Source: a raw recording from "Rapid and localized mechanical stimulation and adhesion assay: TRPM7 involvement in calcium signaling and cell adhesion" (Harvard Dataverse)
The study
The authors vibrate the gel beside cultured human umbilical vein endothelial cells (HUVECs) with a glass probe and image intracellular calcium, comparing gel coatings and, in a separate series, TRPM7 siRNA with non-targeting siRNA.

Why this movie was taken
It is one of many single-field recordings, not chosen for what it shows. It belongs to the gel-coating series, in the fully fibronectin-coated control condition (file label NORMAL; 20 kPa polyacrylamide, crosslinker-activated, no siRNA, 37 C). Left: DIC. Right: same field, YPet/ECFP ratio of the Cameleon FRET sensor (higher = more calcium), log colour scale: blue <=1.5, cyan 2.0, green 2.7, yellow 3.7, red >=5. Brightness follows sensor fluorescence; colour in dim areas is unreliable. 40x widefield, about 0.4 µm per pixel (inferred). There are 16 unevenly spaced frames, at 0, 30, 60, 90, 120, 212, 217, 227, 237, 247, 257, 287, 317, 347, 377 and 407 s. The stimulus (about 207 Hz, brief, probe set 6 µm from the cell edge, then lifted) falls in the gap between frames 5 and 6; it is not filmed and the probe position is not logged. Fluorescence was smoothed and background-subtracted, without bleach or drift correction.

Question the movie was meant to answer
Does the calcium ratio differ before and after the vibration, and if so where, when and for how long?

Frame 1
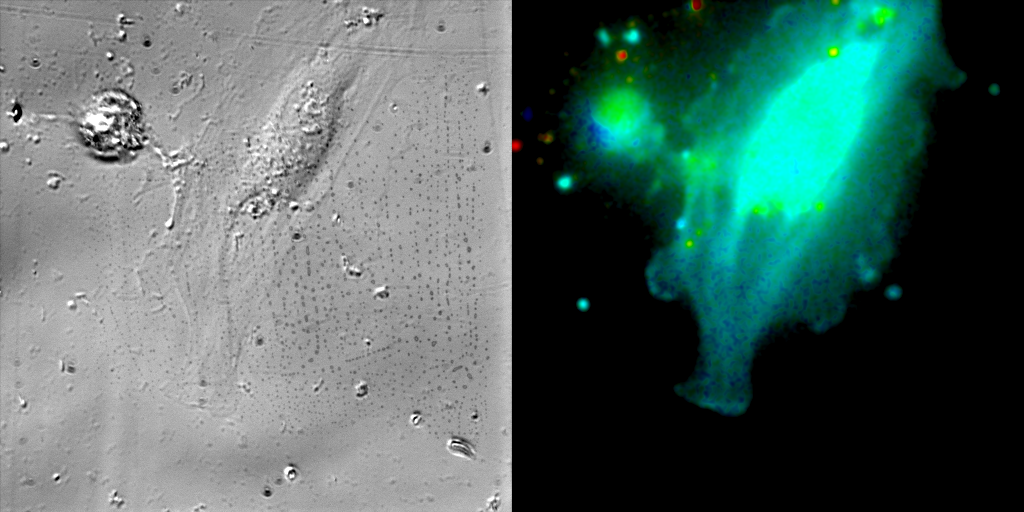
The main cell is a HUVEC, an endothelial cell from the lining of the umbilical vein, spread and elongated on a soft fibronectin-coated gel. Its integrins bind fibronectin and couple the gel to the actin cytoskeleton, so vibrating the gel should pull on the adhesions and the membrane. In endothelial cells generally, pumps in the plasma membrane and ER keep cytosolic calcium near 100 nM, against a far higher level outside and in the ER. Opening stretch-sensitive channels (TRPM7 is the study's candidate) or ER release channels would therefore raise it quickly. Calcium binding folds the Cameleon sensor, increasing FRET from ECFP to YPet and raising the ratio.

Before stimulation, the cell appears to be at rest: the ratio is fairly even at about 2.1 across the thick cell body, with no strong hot spot or wave front. The tail, which ends in a fan-shaped foot, reads slightly lower (about 2.0) and the side margins slightly higher (about 2.2), but the sensor signal is weaker there, so these differences need not be calcium. The higher-ratio puncta near the body are probably vesicles or autofluorescent granules rather than calcium signals. A rounded, granular neighbour, perhaps poorly attached or dying, reads somewhat higher on one side and lower on the other, and is a poor reference. One frame cannot establish stability; the next four supply the baseline.

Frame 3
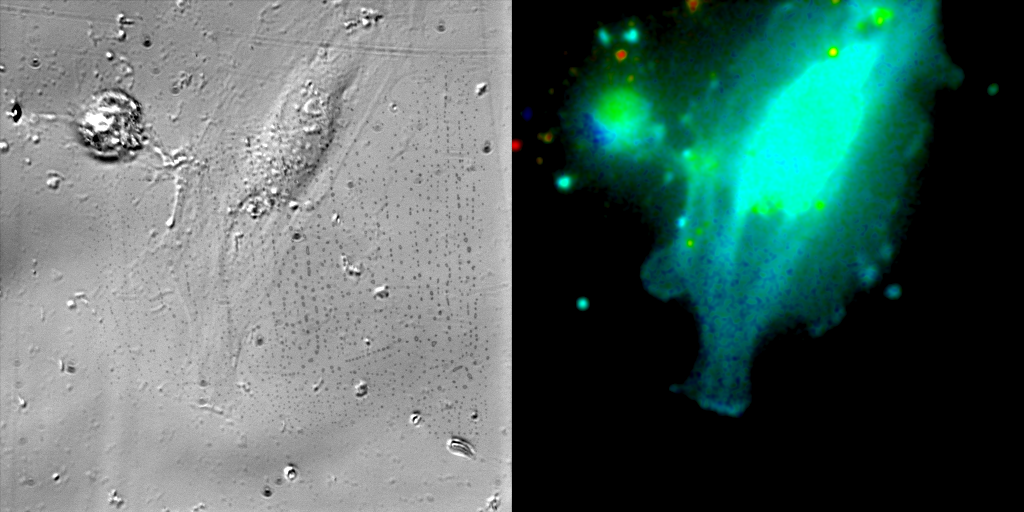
The endothelial cell holds its resting calcium level through the first minute of baseline while its thin margins keep remodelling. The Cameleon ratio in the body stays near 2 with no wave or spreading hot spot, so influx and ER leak are probably balanced by pumping into the ER and out of the cell. Brief transients between exposures, about 30 s apart, could be missed. The speckle in the tail shifts between frames but is weak-signal noise, and the high-ratio puncta persist almost in place, favouring granules over calcium release events.

The side lobe above the tail pushes outward by roughly 2 µm while its rim dims to match its interior and the DIC ridges over it soften, as if an earlier ruffle were spreading into a flat sheet. The foot bulges slightly, then draws back, its near-side corner thinning to a spike. This is probably actin-driven protrusion alternating with local retraction, with the spike perhaps held by an adhesion. It happens without a detectable body-wide calcium rise, so edge movement alone after vibration would not demonstrate a response.

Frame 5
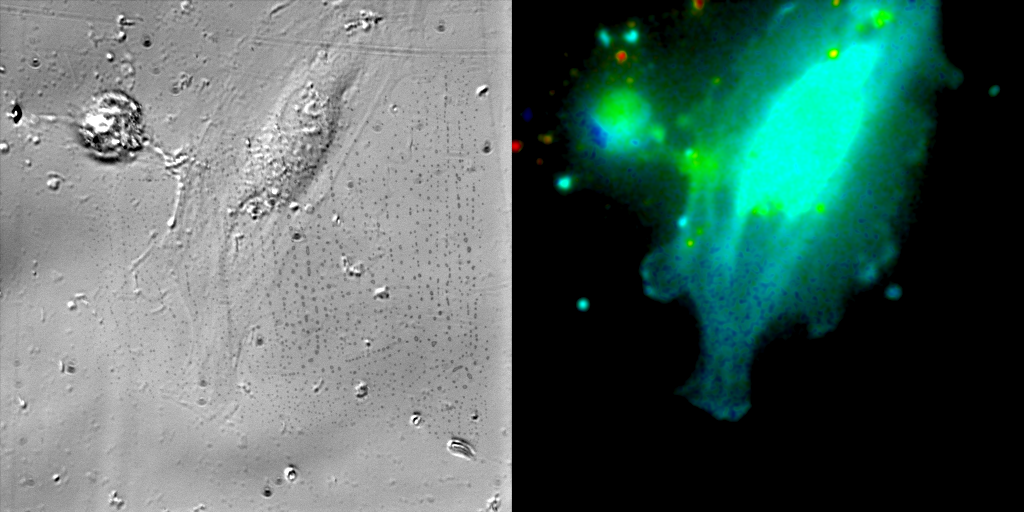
Just before the vibration, the cell body remains at resting calcium, with a Cameleon ratio still near 2, but the baseline is not quiet everywhere. By the recording's timetable, a local ratio rise appears at 90 s where the rounded neighbour's branched process meets the main cell's side, its centre climbing from about 2.5 to 3.1. It tapers away over about 20 µm into the cell's margin without lifting the body, and by 120 s it has weakened to about 2.8 and covers roughly half the area. This is probably a spontaneous local calcium entry or release, held in place by buffering and already being pumped down, in either the margin or the neighbour's process; I can't tell which. The sensor is fairly bright there and the rise is broad and smooth, so a moving autofluorescent granule explains it less well. In migrating cells, local calcium pulses at the front depend on TRPM7 and on IP3-receptor release (PMC8158756), so such events need no applied vibration. A rise at this contact after stimulation would therefore be weak evidence of a response.

The side lobe has stopped simply advancing: its interior dims while its rim brightens, and DIC shows a new ridge there, probably the edge lifting into a ruffle. The foot's near-side spike broadens as the tip pushes slightly outward, suggesting renewed protrusion.

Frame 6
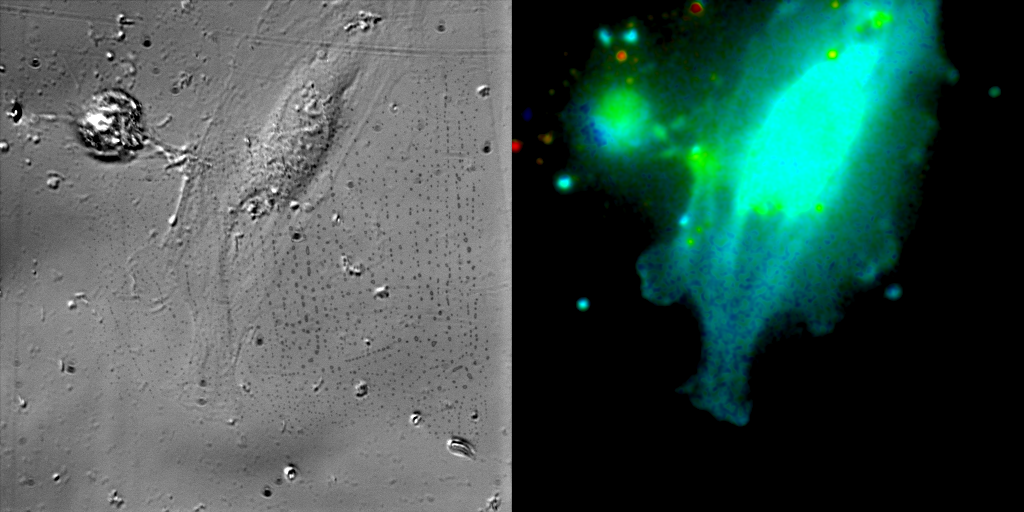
By the recording's own timetable this is 212 s, the first view after the vibration, and the previous frame was at 120 s. The endothelial cell shows no body-wide calcium rise. Its Cameleon ratio stays near 2, with no wave or new hot spot. Either the vibration opened too few channels to change bulk calcium, or a brief rise was pumped away before this view. The second is the less likely, because imaging resumed right after the probe was lifted, and two other HUVECs on the same coating were still climbing steeply at their first view after stimulation. This frame alone can't exclude it.

The raised ratio at the neighbour's contact is essentially where it was before the gap, near 2.8 at its centre and of similar extent. The vibration has therefore neither boosted nor abolished it in any way that lasts to this view.

The margins keep remodelling. The side lobe rounds outward by about 2 µm, with extra DIC ridges that fit continued ruffling, and the foot's far corner advances while its near side draws in. The lower part of the neighbour's process has thinned, perhaps by retracting or flattening. Similar edge movement preceded stimulation, and 92 s elapsed, so none of this need be caused by vibration.

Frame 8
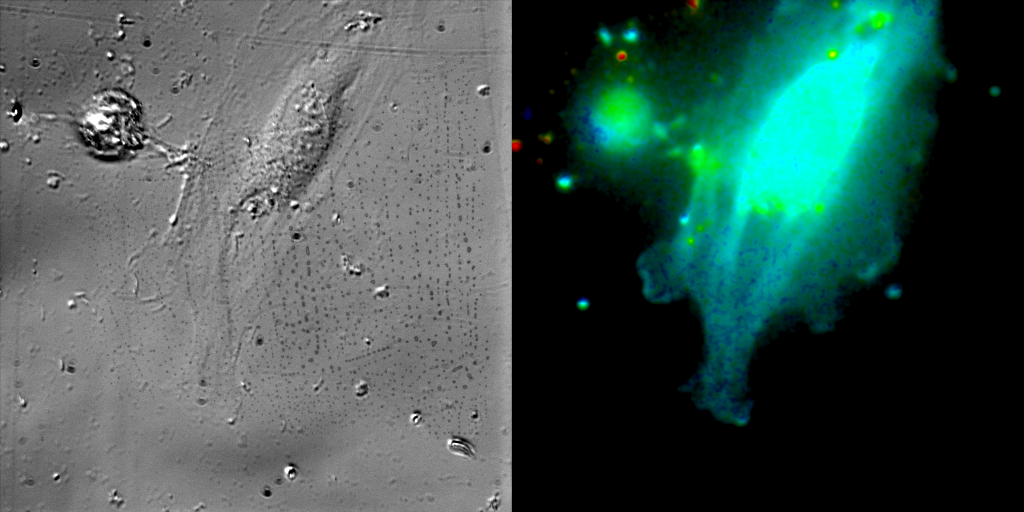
The endothelial cell still shows no calcium response. By the recording's timetable these views are at 212, 217 and 227 s, so only 15 s has passed. The body's Cameleon ratio stays near 2, with no wave moving out from an edge and no rise in the tail. A slowly building response, such as ER release followed by store-operated entry, is therefore not apparent so far. A brief spike finished before 212 s remains possible. The patch at the neighbour's contact sinks slightly, from about 2.8 to 2.6 at its centre, and shrinks by roughly a third. That fits calcium being slowly cleared from a local rise that began before stimulation, and is the opposite of what a fresh response there would give.

The side lobe barely advances, but its rim brightens and the nearby DIC ridges sharpen. The margin is probably folding up into a ruffle, thickening the edge. The raised ratio along the foot's rim at 227 s is probably not calcium, since isolated specks show the same paired high and low fringes of misaligned YPet and ECFP images. The ruffling continues the pre-stimulus remodelling at steady bulk calcium.

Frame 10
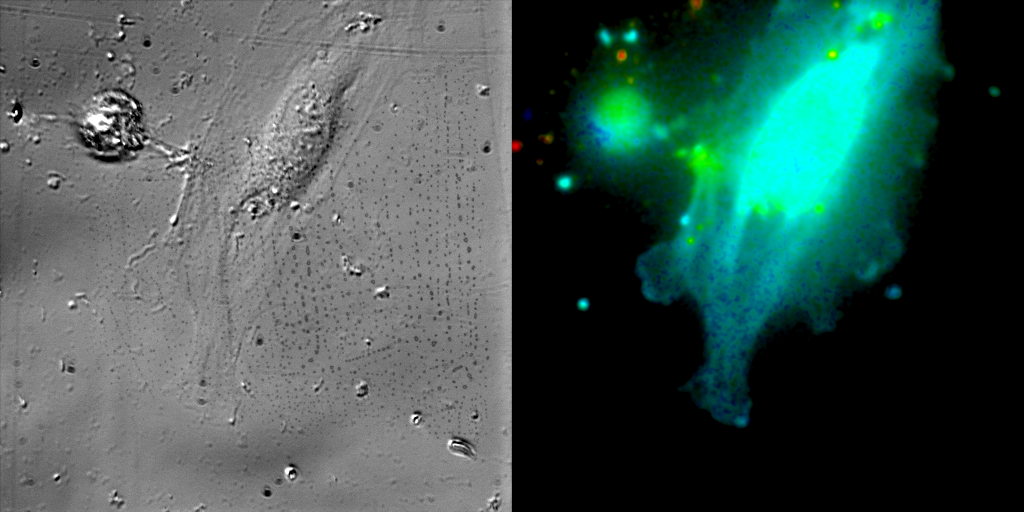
The endothelial cell body remains at resting calcium 35 s after the first post-stimulus view, at 247 s on the recording's timetable. Its Cameleon ratio stays near 2, with no wave entering from the margins and no rise in the tail. A delayed ER release followed by store-operated entry is becoming less likely, although a spike completed before 212 s is still possible. The patch at the neighbour's contact has begun to climb again, from about 2.6 to 2.85 at its centre, without reaching the body. The margins elsewhere stay steady, so this is probably a real, modest local calcium change at a site that was already active before stimulation.

The side lobe's ruffling moves along its edge. The lower DIC ridges fade while the upper one grows within 20 s into a tall, continuous, wavy fold more than 10 µm long, as the outline becomes scalloped with little net advance. One stretch of the ruffle is probably settling while actin lifts the upper margin, so the edge keeps folding rather than flattening. The foot's near-side outline hardly moves. The margin again reorganises quickly without a detectable bulk calcium change.

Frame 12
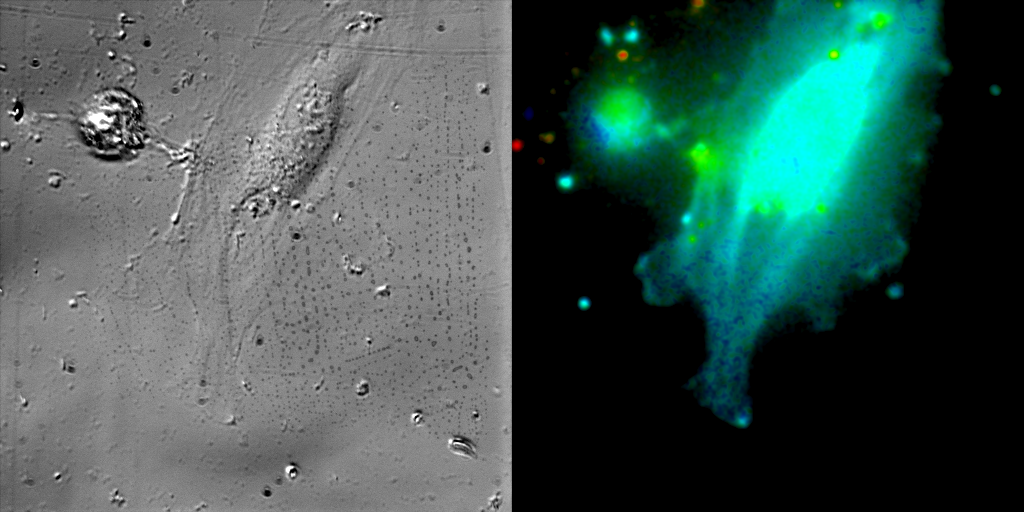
The endothelial cell body keeps resting calcium to 287 s on the recording's timetable, 75 s after the first post-stimulus view. It stays near a Cameleon ratio of 2, without a wave or oscillation at the sampled times, so a delayed, sustained response looks unlikely; a spike completed before 212 s remains possible. The patch at the neighbour's contact, however, completes a second local rise: its centre reaches about 3.1 at 257 s, as high as before the vibration, and is still about 2.9 and equally broad at 287 s. It again fades out within about 20 µm, so local entry or release there probably waxes and wanes over a minute or more while buffering and pumps shield the body. Because the same site rose during the baseline, this second rise cannot be credited to the stimulus.

The margins shift toward retraction. The continuous DIC fold over the side lobe shortens and breaks up, and its remnant compacts into a knot where the rim brightens, while the lobe's upper shoulder draws in by about 1 µm and leaves a notched edge. The foot also narrows toward a bright tip, perhaps as actomyosin pulls its edge back between adhesions. Across the cell, one lamella corner becomes more pointed. Such local changes occurred before vibration and still need no bulk calcium change.

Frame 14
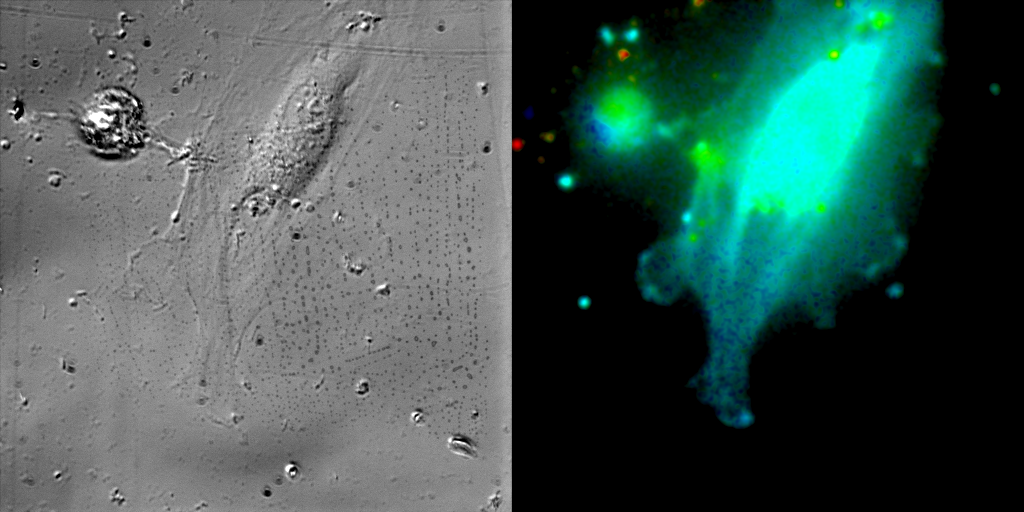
The endothelial cell makes its largest calcium change of the recording so far: a local, brief rise at the end of the cell that leaves the field. At 317 s on the recording's timetable, the Cameleon ratio there climbs from about 2.1 to well over 3, peaking near 3.7 in the adjoining lamella, and grades down into the near end of the body, fading out about 40 µm from the field's edge. The rest of the body and the tail stay near 2, and by 347 s the rise is gone.

This is probably channel entry or ER release, confined by buffering and cleared by pumping; it could also be the edge of a wave from outside the field. It begins between 287 and 317 s, 75 to 105 s after the first post-stimulus view. A spontaneous event is more plausible than a delayed response: two other HUVECs on the same coating show local edge rises before any vibration, and the cells there that do respond are already rising at their first view afterwards. The patch at the neighbour's contact meanwhile eases down slightly, so the two sites are not visibly coupled.

At the opposite end, the side lobe's rim brightens again beside a new DIC ridge and the foot's tip blunts, suggesting renewed ruffling without a local calcium rise.

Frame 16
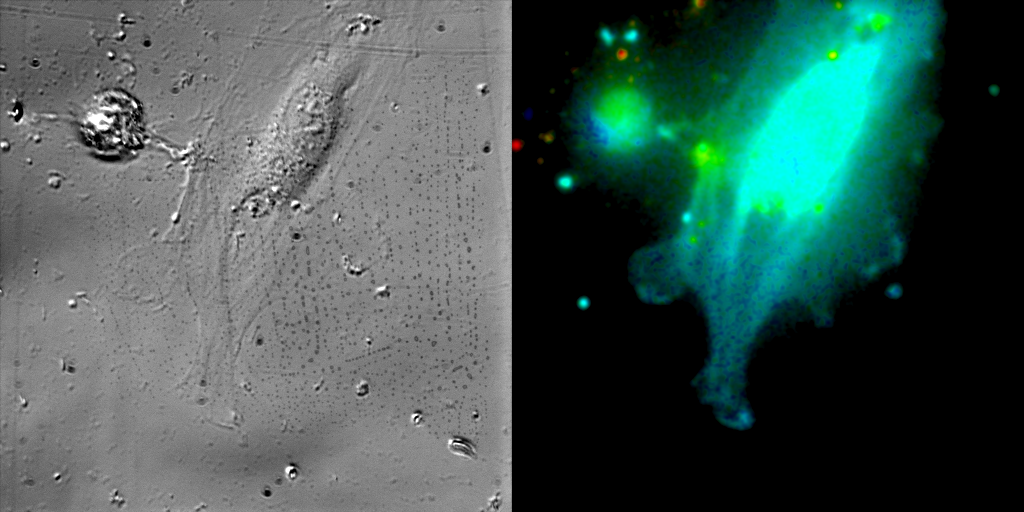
The endothelial cell body ends the recording at resting calcium. Its Cameleon ratio stays near 2, and the local rise near the field's edge does not recur at 377 or 407 s, so it was an isolated transient within these samples. At 377 s, isolated specks and the margins carry paired high and low fringes that vanish by 407 s, so the raised ratio along the foot and lobe rims is probably misalignment of the YPet and ECFP images. The patch at the neighbour's contact dips to about 2.7 at 377 s and climbs to about 3.0 by 407 s, a third local rise at the same place. The misalignment may exaggerate the dip, but 407 s also stands above 347 s. It again stays out of the body.

The side lobe spreads outward by roughly 3 µm into a rounder, smoother sheet, while its upper rim dims and the DIC ridges over it fade. The ruffle is probably flattening as actin polymerisation pushes the margin forward again. The foot changes little.

The recording therefore shows no sustained, body-wide difference after vibration. It cannot strictly exclude a brief spike before 212 s, and nothing ties the late edge transient or the recurring contact rises to the stimulus.

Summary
Times follow the recording's timetable. The endothelial cell holds cytosolic calcium low by balancing entry and ER leak against pumping. Vibrating the gel should pull on its integrin adhesions and could open stretch-sensitive channels, which the Cameleon sensor would report as a higher ratio. The cell body stays at about 2.1 through the baseline (0-120 s) and at every view from 212 to 407 s. Calcium changes only locally. Where the neighbour's process meets the cell's side, the ratio climbs to about 3.1 at 90 s, eases, peaks again at 257 s and rises once more at 407 s. At the cell end that leaves the field, it rises well above 3 at 317 s and is back to rest by 347 s.

The margins remodel throughout. The side lobe ruffles, settles and ends roughly 7 µm further out than at 0 s, while the foot narrows and its tip moves outward by about 6 µm. This is probably actin-driven protrusion with local retraction, at steady bulk calcium.

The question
This movie answers the question partly. The calcium ratio shows no sustained, body-wide difference: the body's ratio before and after differs by less than 2%. The closely spaced views from 212 to 257 s show no wave or slow build-up in the body. The edge rise at 317 s lasts less than 60 s, between clear views at 287 and 347 s, and starts 75 to 105 s after the first post-stimulus view, so it cannot be tied to the vibration. The contact patch rises before the stimulus too, and is unchanged between 120 and 212 s. A spike completed before 212 s would be missed, but this is unlikely: imaging resumed right after the vibration, and two other cells on the same coating were still rising at their first view. A third, like this one, showed no rise. In the group's earlier work with a different probe setting, all control cells responded, 80% of them globally (PMC3203865), so this cell looks like a non-responder, perhaps because the probe, whose position is unknown, coupled weakly. One cell without an unstimulated control cannot show that vibration has no effect.

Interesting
1. The cell end leaving the field shows a brief calcium rise at 317 s that grades over about 40 µm into the near body. It could be local channel entry, ER release or the edge of a wave from outside the field. Two other cells on this coating show local edge rises before stimulation, which favours a spontaneous event. I am fairly sure of the rise, which is sampled once, but not of its cause. Faster, wider imaging of unstimulated cells, with calcium-free medium or ER depletion, would test this.

2. The contact with the neighbour rises and falls repeatedly, peaking at 90 and 257 s and rising again at 407 s, always within about 20 µm. The changes are several times larger than those in nearby margins, and the sensor is not dim there, so a recurring local calcium signal is more likely than fixed autofluorescent material. TRPM7-dependent pulses occur at the front of other migrating cells (PMC8158756). I am moderately confident of a calcium origin and unsure which cell carries it. Calcium chelation, a calcium-insensitive sensor and a membrane marker would separate these.

3. The side lobe cycles through protrusion, ruffling and flattening without a detectable bulk calcium change. Margin actin may run independently of bulk calcium, though near-membrane signals could be missed. I am confident of the movement and moderately so of the independence. A membrane-targeted sensor imaged with labelled actin, plus Rac or Arp2/3 inhibition, would test it.

